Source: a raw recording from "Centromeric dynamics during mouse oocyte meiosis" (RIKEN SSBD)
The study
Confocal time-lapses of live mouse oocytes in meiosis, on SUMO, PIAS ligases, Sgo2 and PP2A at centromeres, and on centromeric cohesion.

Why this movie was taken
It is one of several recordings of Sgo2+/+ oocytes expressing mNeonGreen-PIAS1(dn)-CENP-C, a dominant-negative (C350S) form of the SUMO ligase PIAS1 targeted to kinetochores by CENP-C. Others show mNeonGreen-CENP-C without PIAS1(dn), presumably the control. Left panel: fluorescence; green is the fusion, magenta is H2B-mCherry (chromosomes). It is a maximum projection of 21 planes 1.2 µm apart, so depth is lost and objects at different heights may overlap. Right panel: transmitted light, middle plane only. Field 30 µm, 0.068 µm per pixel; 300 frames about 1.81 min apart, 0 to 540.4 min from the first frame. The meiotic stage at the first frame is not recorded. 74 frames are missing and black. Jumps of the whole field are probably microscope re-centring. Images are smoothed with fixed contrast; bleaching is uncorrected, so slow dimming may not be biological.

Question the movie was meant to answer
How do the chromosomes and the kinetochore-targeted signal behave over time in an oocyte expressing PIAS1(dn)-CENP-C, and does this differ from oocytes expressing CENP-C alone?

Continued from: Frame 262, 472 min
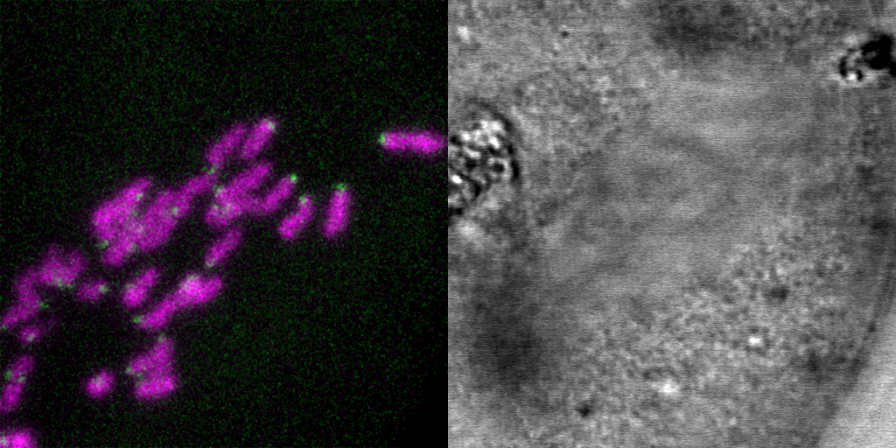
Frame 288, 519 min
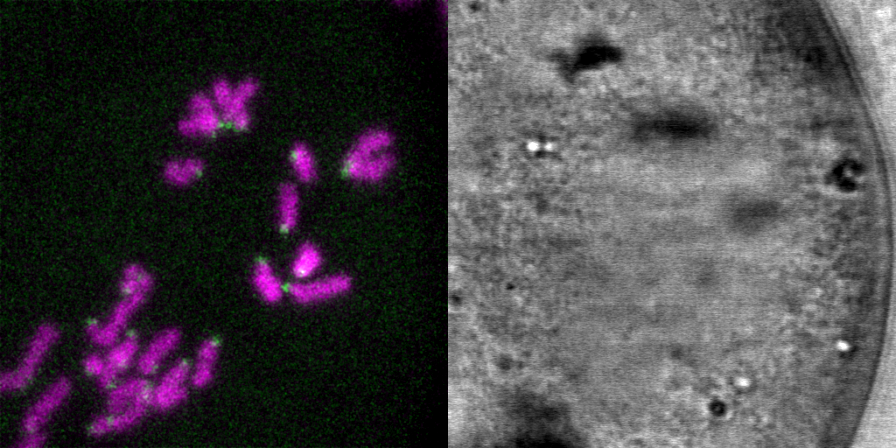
The oocyte's chromosomes have drawn apart into two groups again, about eight hours after anaphase I began, still without a metaphase II plate. The band first loosens, and by 502 min separate bodies lie along the space between a crowded group of roughly parallel rods and a looser group nearer the cortex. Several carry their PIAS1(dn)-CENP-C punctum at the end facing the looser group, as expected for kinetochore-led travel, though I cannot trace individuals. By 519 min about 4 µm separates the groups, and about a dozen bodies, most with kinetochores inward, surround a clear interior, probably a spindle pole. The cell edge stays smooth, so no second polar body is forming.

Several well-isolated rods have one end punctum, and two touching rods at 519 min have kinetochores at non-matching ends, so they are not sisters joined there. One V-shaped body at 502 min, with two puncta about 1 µm apart at its apex, looks like a retained sister pair, but by 508 min it has become two separate rods, each with its own end punctum. Either unrelated chromatids had touched, or a last sister pair came apart. Extensive loss of sister cohesion is now more likely than a mixture with many intact pairs, although the crowded group cannot be judged.

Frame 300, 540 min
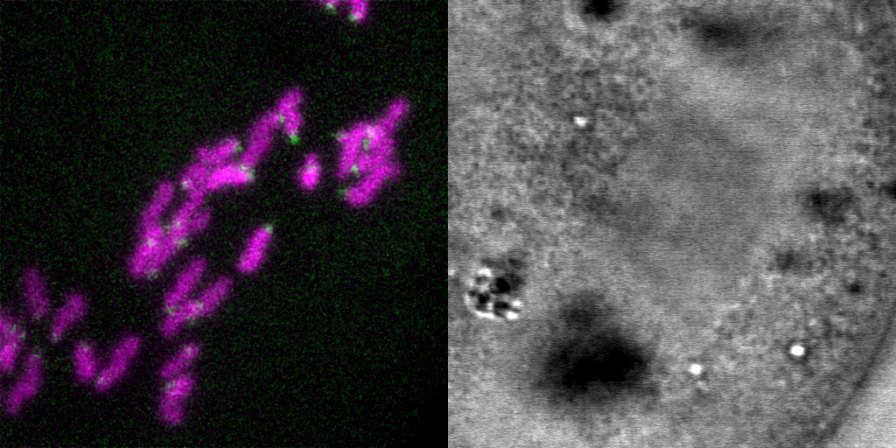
The retained chromosomes redistribute once more, ending the movie without a metaphase II plate or second polar body, more than eight hours after anaphase I. By 526 to 530 min single rods bridge the gap between the groups, some with their PIAS1(dn)-CENP-C punctum toward one group and neighbours with it toward the other, as expected for chromatids pulled to different poles. By 540 min most bodies form a broken band over 30 µm long beside the granule-poor zone, though turning of the oocyte contributes.

One rod, apparently separate at 526 min, lies by 530 min against two others with their kinetochores converging. Such contacts between kinetochore ends can mimic a sister pair.

Overall, homologues separated in meiosis I, but the chromosomes never stably aligned in meiosis II. Premature loss of centromeric cohesion is now the likeliest explanation, though its extent is unmeasured. PIAS1(dn)-CENP-C stayed at kinetochores throughout. Two CENP-C-only oocytes that divided had aligned or compact chromosomes within about 195 min of anaphase I, so the fusion's PIAS1(dn) part is a good candidate for the cause, although few oocytes, recorded on different days, are compared.

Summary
In meiosis I, kinetochores pull homologues apart while Sgo2-PP2A normally protects the centromeric cohesin that sister pairs need to biorient in meiosis II. This oocyte started with condensed bivalents, most likely on a tilted metaphase I plate. They were still joined at 29 min, loosened by 33 min, parted with kinetochores leading, and were about 8 µm apart by 43 min. A polar body formed around the outer set and lay beside the oocyte at 132 min.

The retained chromosomes compacted by 74 min without visible decondensation, then opened into an arc at 92 to 110 min, probably around a meiosis II spindle. At its end a V-shaped body, resembling a sister pair, came apart into two rods between 99 and 105 min. From 132 min the chromosomes scattered, regathered and redistributed, forming recurrent rosettes with kinetochores inward (266, 345 to 358, 427 to 437 and 519 min). Many bodies were short rods with one end punctum. No stable metaphase II plate or second polar body appeared by 540 min. Premature sister separation is the likeliest explanation, though faulty attachment of intact pairs could contribute.

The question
This movie, compared with others from the study, answers the question in part. With PIAS1(dn)-CENP-C, homologues separate in an orderly way, but chromosomes fail to align stably in meiosis II (132 to 540 min). The fusion stays at kinetochores throughout; its puncta dim until about 325 min and then partly recover together with H2B-mCherry, so this is probably imaging or depth, not relocation.

Two CENP-C-only oocytes also compacted and loosened after anaphase I, and one scattered widely for a time, so that phase is normal. Both then gathered: about 195 min after anaphase I one had a narrow plate about 12 by 7 µm and the other a compact group about 12 by 10 µm, without rosettes. This oocyte was still dispersed about 510 min after anaphase I. A second dividing PIAS1(dn) oocyte aligned many chromosomes into a band, but several rods stayed near one pole until its recording ended about 410 min after anaphase I. The difference therefore appears in meiosis II, with variable strength. One further oocyte of each kind never reached anaphase I.

The body counts (about 30 at 184 min, 25 at 197 min, 24 at 403 min), the single-punctum rods and the V-shaped body that came apart by 508 min favour wide cohesion loss. This is the outcome known for oocytes without Sgo2, whose homologues part normally but whose sisters fall apart in anaphase I [PMC5612927]. They do not prove it: overlap and missing frames prevent tracing of pairs, and isolated bodies here are no smaller than isolated bodies in a CENP-C-only oocyte by a fixed margin. Few oocytes, recorded in different sessions, are compared, and expression levels are unknown.

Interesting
1. Chromosomes repeatedly form and leave rosettes, and the gap between the two groups opens and closes (about 6 µm at 266, bridged at 277, 7 µm at 324, under 3 µm at 334 min). Single chromatids may be shuttling between poles as attachments are lost and remade. I am fairly confident of the recurrence, less of the cause, since the oocyte also turns. Labelled tubulin and faster 3D tracking would test it.

2. A candidate sister pair comes apart at 99 to 105 min, about 70 min after anaphase I began and before the wide scattering. Cohesion may thus have been lost or weakened around anaphase I and given way under early spindle forces. My confidence is moderate to low, because overlapping neighbours could look the same. Rec8-stained chromosome spreads at 60, 100, 130 and 300 min, with a securin or cyclin B reporter, would show when cohesion fails.

3. Apparent sister pairs are unreliable in this projection. Rods that lie side by side at 427 min or form a V at 502 min are apart one to six minutes later. Counting pairs in single frames would overestimate retained cohesion. I am fairly confident of the separations; full z-stacks would show whether the rods had truly touched.

